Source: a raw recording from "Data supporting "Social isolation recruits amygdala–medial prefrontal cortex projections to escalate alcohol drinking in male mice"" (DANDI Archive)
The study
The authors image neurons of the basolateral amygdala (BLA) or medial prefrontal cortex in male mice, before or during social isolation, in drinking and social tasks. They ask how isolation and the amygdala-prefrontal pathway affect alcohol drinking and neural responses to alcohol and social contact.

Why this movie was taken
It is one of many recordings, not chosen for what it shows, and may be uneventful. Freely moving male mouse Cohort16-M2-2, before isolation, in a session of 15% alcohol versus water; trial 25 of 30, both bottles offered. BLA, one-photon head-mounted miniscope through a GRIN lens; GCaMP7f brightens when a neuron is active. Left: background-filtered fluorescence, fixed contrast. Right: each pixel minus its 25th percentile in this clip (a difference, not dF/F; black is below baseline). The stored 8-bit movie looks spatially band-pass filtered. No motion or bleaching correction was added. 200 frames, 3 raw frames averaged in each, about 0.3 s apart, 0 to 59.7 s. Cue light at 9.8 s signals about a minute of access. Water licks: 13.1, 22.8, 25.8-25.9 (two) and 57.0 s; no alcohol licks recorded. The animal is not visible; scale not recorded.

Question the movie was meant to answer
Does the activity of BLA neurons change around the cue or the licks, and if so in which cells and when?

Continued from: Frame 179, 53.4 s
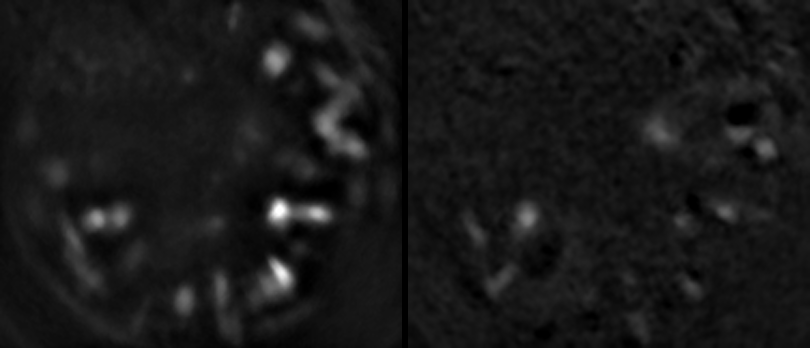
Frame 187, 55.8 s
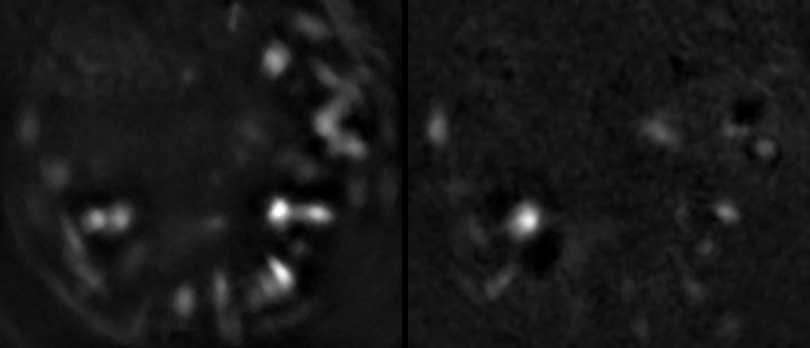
Several neurons on opposite sides of the field begin or renew firing in the two seconds before the 57.0 s lick. The inner lower-left neuron fades until about 54.6 s, then climbs in steps from 54.9 s to well above its 51.3 s peak by 55.8 s, which fits a second, stronger burst. The left-rim neuron starts in the same frame, 54.9 s, and strengthens; this is the cell that fired near 15, 28, 35 and 39 s. The outer member of the bright pair is near baseline at 54.6–55.2 s, then clearly raised from 55.5 s. Weaker rises appear at 55.5 s in the slender cell and the dim cell below the bright pair, and the small oblique cell begins to brighten again by 55.8 s.

The edges from the earlier shift had mostly faded by 54.3 s, and the main cells stay in place, so spiking explains these rises best. Shared input, perhaps during approach to the spout, is possible, but these cells have fired far from licks too. A new dark zone on the other side of the bursting neuron further supports a filtering halo rather than inhibition.

The dim neuron near the centre peaks near 54.3 s and then wanes, and the long-active right-hand neuron keeps fading.

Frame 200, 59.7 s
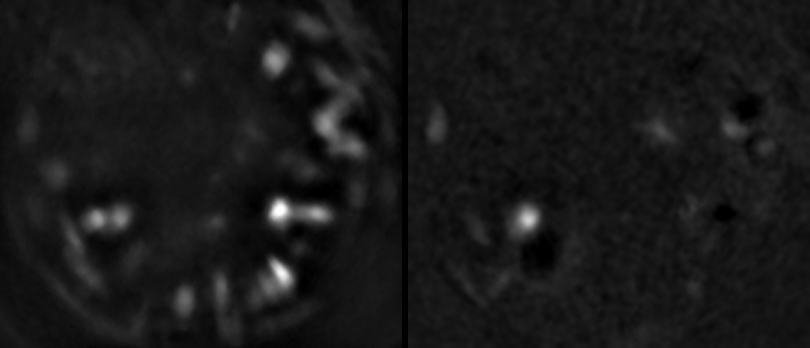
The 57.0 s water lick brings no clear new recruitment, and the bouts that began before it wind down. The inner lower-left neuron peaks at 56.1 s, then fades slowly but remains well raised at 59.7 s, fitting calcium clearance after a burst. The left-rim neuron peaks in the same frame and declines. Its companion, the oblique cell, and the elongated cell near the rim peak at 56.4–56.7 s and fade too, while the outer member of the bright pair falls below its usual level by 59.7 s. All these peaks precede the lick.

At 57.0–57.9 s, thin streaks along the rim, partly the slender cell, and mixed bright and dark spots at the bright pair show that the tissue moved around the lick, possibly with the animal. A modest patch in the right-hand cluster, already rising from about 55.8 s, steps up in the lick frame and outlasts most of the streaks. Weak firing there is possible, but movement coincides with the step.

The dark zone at the oval neuron appeared in step with its neighbour's bursts, so a filtering halo is the likely cause, on top of its own low, quiet signal. Across this trial, activity turns over cell by cell and in small recurring groups, with no consistent cue or lick response.

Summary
BLA neurons encode cues, tastes and internal state through spiking, which GCaMP7f reports as a fast calcium rise and a slower decay. Here a sparse, changing minority was active at any moment, and single bouts typically faded with time constants of about 2–14 s. Before the cue, the oval lower-left and lower-edge neurons were already raised (0.0 s), and the slender, rod-shaped and oval cells fired in turn at 6–8 s. A small central cell fired from 9.3 s, just before the 9.8 s cue. Near 20 s, two neighbours in the right-hand cluster and a cell below the bright pair became active within about a second. The same three fired again at 27–28 s, after the paired licks. One cluster cell then re-fired alone near 31.2, 33.3 and 37.2 s before a slow decay (45.6 s). The left-rim neuron and a small oblique cell beside the slender one shared bouts near 15, 28, 34.5, 38.5 and 55–56 s. The outer member of the bright pair fired repeatedly throughout. Late on, three left and lower cells lit near 47.5 s, and the inner lower-left neuron burst at 51 and 55–56 s. Small tissue shifts near 35, 48, 53 and 57 s complicate some weaker changes.

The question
Partly. Individual neurons changed near events, but no response was consistent. The central cell began to rise at 9.3 s and was past half its peak by 9.6 s, before the cue. Only the outer member of the bright pair rose soon after it (10.8 s), as it also did before the cue. The best lick candidate is the cluster cell that rose within 0.3 s of the 22.8 s lick and again by 27.3 s, over a second after the paired licks. However, it first fired near 19.8 s without a lick, stayed silent after the 13.1 s lick, later re-fired far from drinking, and made no clear rise at 57.0 s. An elongated left-rim cell lit about a second after the 13.1 s lick but also fired at other times. The densest cluster of onsets followed the paired licks by 1–3 s, yet similar groups formed near 20 and 55 s without a lick just before. Overall, onsets in the 1.5 s after licks or cue were about as many as expected by chance. Alcohol cannot be assessed because no alcohol licks occurred.

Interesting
1. Two neighbouring right-hand neurons started a bout together near 27 s, but only one fired again, three times over the next ten seconds, keeping it bright beyond 45 s. This could mean shared input with different cell-intrinsic or recurrent persistence. I am fairly sure of the re-firing, not the cause. Test by deconvolving traces and measuring co-activation across all 30 trials.

2. The left-rim and oblique cells started within about a second of each other in at least five bouts, though the oblique cell also fired alone (22.2, 51.6 s). Their onset correlation exceeded every time-shifted comparison in this clip. They may share an input or belong to one ensemble; two parts of one neuron are less likely given the solo bouts. Test session-wide correlations, excluding movement frames.

3. The oval neuron had no clear burst after about 7.8 s, and its signal drained for half a minute, with a time constant near 14 s, against 2–3 s for the outer member of the bright pair. The difference is clear; whether it reflects calcium clearance, buffering or tapering spikes is a guess. Such slow decays also occurred in two other BLA clips from this dataset, so bright cells need not be firing. Test with spike inference calibrated per cell, or paired electrophysiology.

